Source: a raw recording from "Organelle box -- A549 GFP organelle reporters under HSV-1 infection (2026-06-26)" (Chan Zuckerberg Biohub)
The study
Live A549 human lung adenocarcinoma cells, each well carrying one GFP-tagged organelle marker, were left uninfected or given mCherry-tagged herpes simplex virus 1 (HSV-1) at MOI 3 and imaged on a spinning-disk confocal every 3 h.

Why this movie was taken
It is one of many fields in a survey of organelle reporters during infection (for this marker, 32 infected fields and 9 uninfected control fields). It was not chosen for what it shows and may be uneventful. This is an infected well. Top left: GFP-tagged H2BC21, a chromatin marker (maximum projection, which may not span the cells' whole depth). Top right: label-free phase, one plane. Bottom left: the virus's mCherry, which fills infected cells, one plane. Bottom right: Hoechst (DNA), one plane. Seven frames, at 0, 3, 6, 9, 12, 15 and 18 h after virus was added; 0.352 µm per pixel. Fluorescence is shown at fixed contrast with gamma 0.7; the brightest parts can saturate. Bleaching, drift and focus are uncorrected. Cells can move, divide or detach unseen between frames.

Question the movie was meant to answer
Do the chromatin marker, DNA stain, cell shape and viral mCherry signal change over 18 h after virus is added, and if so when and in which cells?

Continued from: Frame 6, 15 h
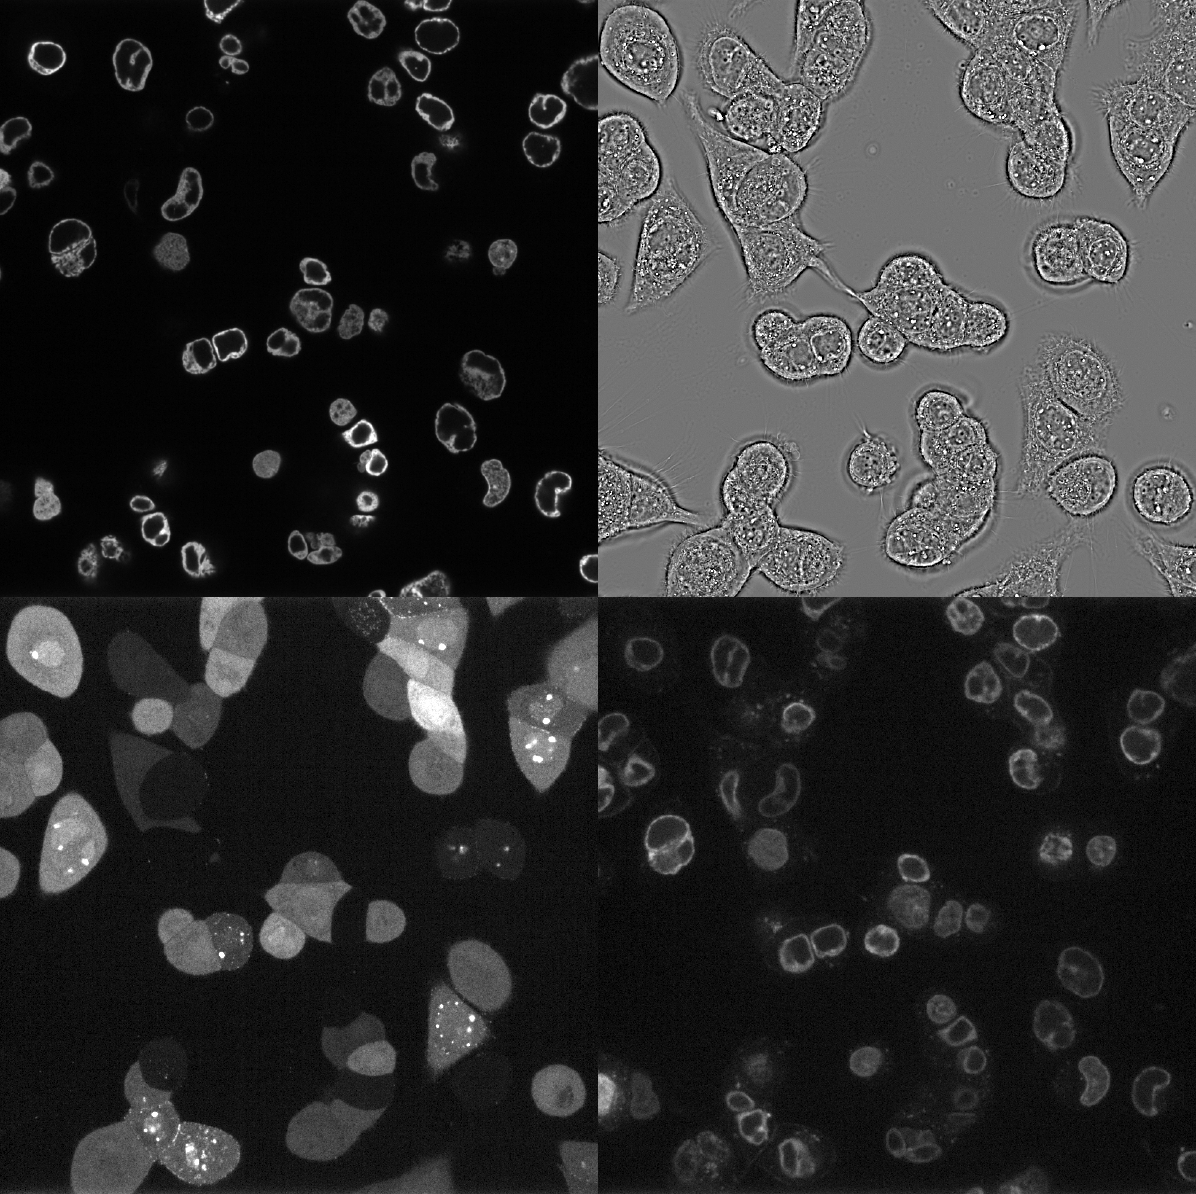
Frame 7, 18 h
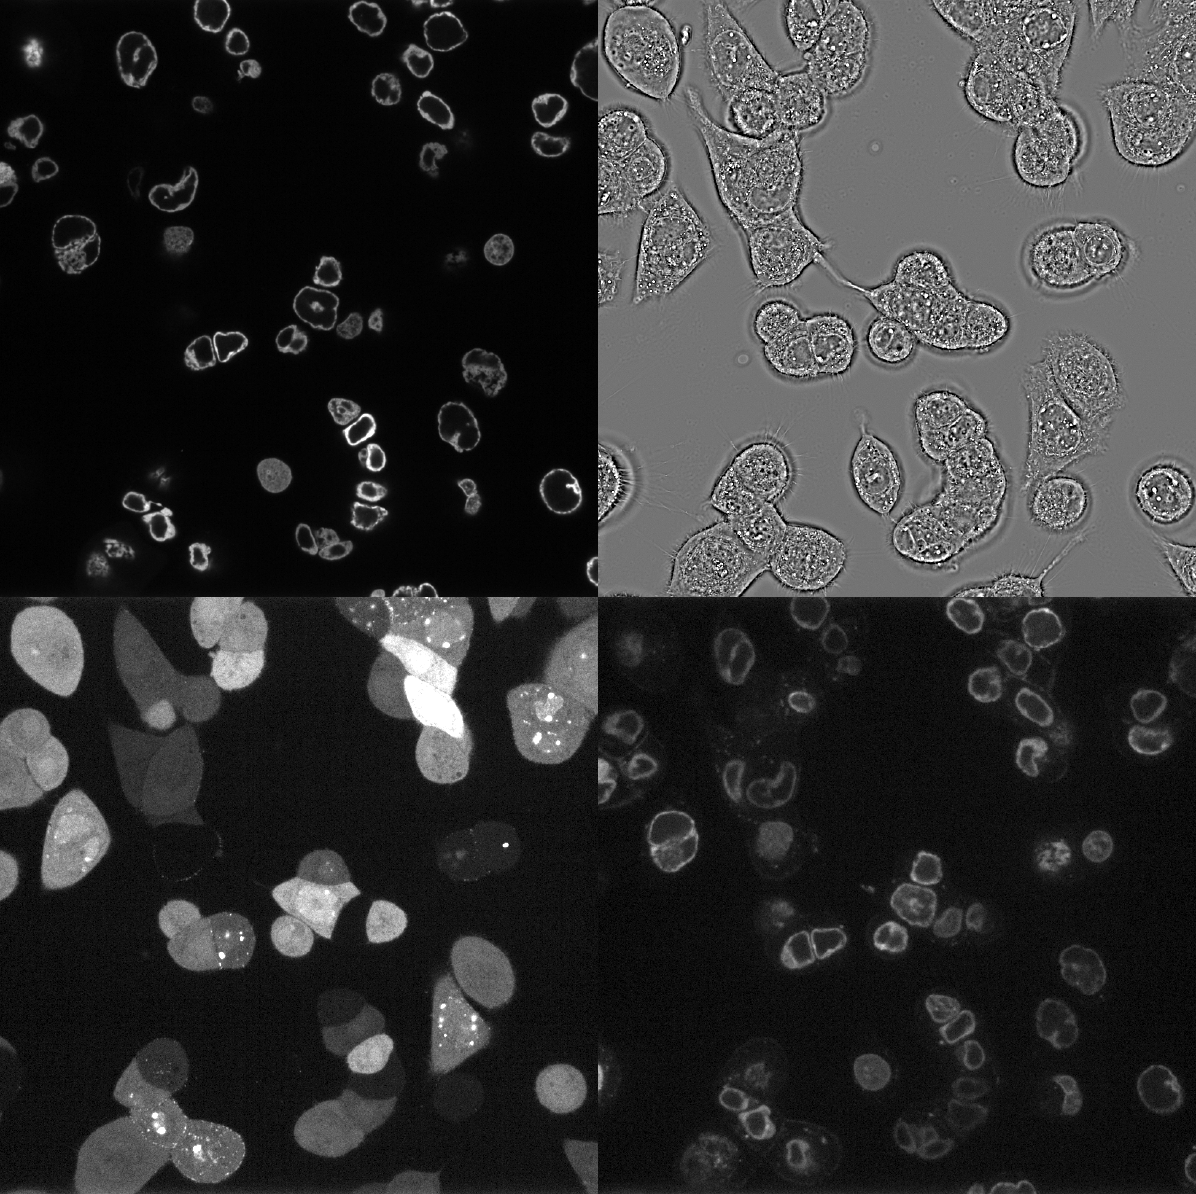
Infection keeps maturing in late cells, and about 60% of nuclei are now hollow. The bent nucleus beside the H2B-poor crescent cell hollows further, and its cell goes from a trace of mCherry to clearly positive. In the central large nucleus, separate pockets give way to one cavity with an H2B rim and small central clump, perhaps as replication compartments merge, which is known from other work (PMC6832731), or because a different level of the nucleus is imaged; mCherry rises strongly. Two upper right cluster cells reach the top of the displayed range.

Some nuclei show less of their chromatin without clear collapse. The upper left cell's H2B ring becomes a blurred, compact patch with blurred Hoechst while mCherry still fills the cell. The nucleus has probably moved partly out of the imaged depth, as it did at 3 h before reappearing whole, so chromatin collapse is not shown. At lower right, a kidney-shaped nucleus shrinks into two small rimmed lobes as its cell rounds tighter, with weak but rising mCherry: infection or death could explain it.

The mCherry-negative lower central cell respreads into a spindle with mottled chromatin, so its rounding was reversible. Another mottled, negative cell below the crescent cell gains mCherry specks around its edge, perhaps adhering virus or debris.

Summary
HSV-1 takes over the nucleus of these A549 cells asynchronously and displaces host chromatin toward its edge. At 0 h, H2B and Hoechst show mottled interphase nuclei with no clear mCherry. By 3 h a few nuclei have H2B-poor interiors, most of them in cells with a first trace of mCherry. Hollow nuclei then rise from about a fifth at 6 h to 40% at 9 h, half at 12 h and 60% at 18 h, while mCherry spreads and brightens and the sheet retracts from 94% to 60% of the field. Two uninfected control fields show no mCherry and no such hollowing; their cells keep dividing and cover more of the field.

From other work, viral replication compartments coalesce and enlarge while H2B is displaced to the nuclear periphery (PMC6832731). That probably explains the rims, but viral DNA was not labelled. At least two nuclei remain mottled and mCherry-negative at 18 h, probably uninfected or delayed. The Hoechst-bright, H2B-poor cell at lower left spreads again by 9 h and keeps its nucleus through 15 h, so it was not dying at 0 h. The cell with scattered H2B clumps at 3 h probably also survived, as the multilobed cell.

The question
Largely answered. All four readouts change. H2B reorganises from 3 h in a minority and in most mCherry-positive cells by 12–18 h. H2B signal per nucleus also falls by about half, more than in controls, though hollowing, rounding and imaged depth contribute. Hoechst follows the same rims, so DNA moves with histones; its overall dimming by about half also occurs in controls, so it is not by itself an infection effect. mCherry is at most a trace at 3 h, clear in a subset at 6 h and rises through 18 h, with large cell-to-cell differences. Other work with an mCherry HSV-1 also found onsets spread over more than 3 h (PMC5671993). Shape changes from 3 h: retraction is absent from controls, so it accompanies infection of the culture, but mCherry-negative cells also round and some cells respread, so it tracks infection poorly cell by cell. The 6, 9 and 15 h frames show this best. Three-hour sampling, unlabelled viral DNA and a single control well leave exact onset and cause unresolved.

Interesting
1. Chromatin displacement can be striking while mCherry is barely detectable, as in the nucleus right of centre (6 h), the central large nucleus (12 h) and the bent nucleus (15 h). Yet most such cells are already slightly above background, and both bridged daughters express mCherry while mottled. The order therefore varies or is unresolved. Imaging every 15 minutes with labelled viral DNA or ICP8, with and without a viral polymerase inhibitor, would test it.

2. The cell by the gap hollows among the first, yet its diffuse mCherry stays low while its chromatin becomes clumpy. This could be abortive infection or host-cell death; confidence is low, partly because nuclei drift out of the imaged depth. Full z-stacks with caspase and membrane-integrity reporters alongside late viral proteins would distinguish them.

3. Rounding reverses in the mottled, mCherry-negative lower central cell (15 to 18 h) and in a positive cell with a compartmented nucleus (9 to 12 h). Adhesion loss may therefore be separable from nuclear takeover. The shape changes are clear, their cause is not. Since uninfected fields do not retract, infected neighbours, soluble signals or undetected early infection are likelier than imaging stress alone. Conditioned medium and focal-adhesion markers would help.

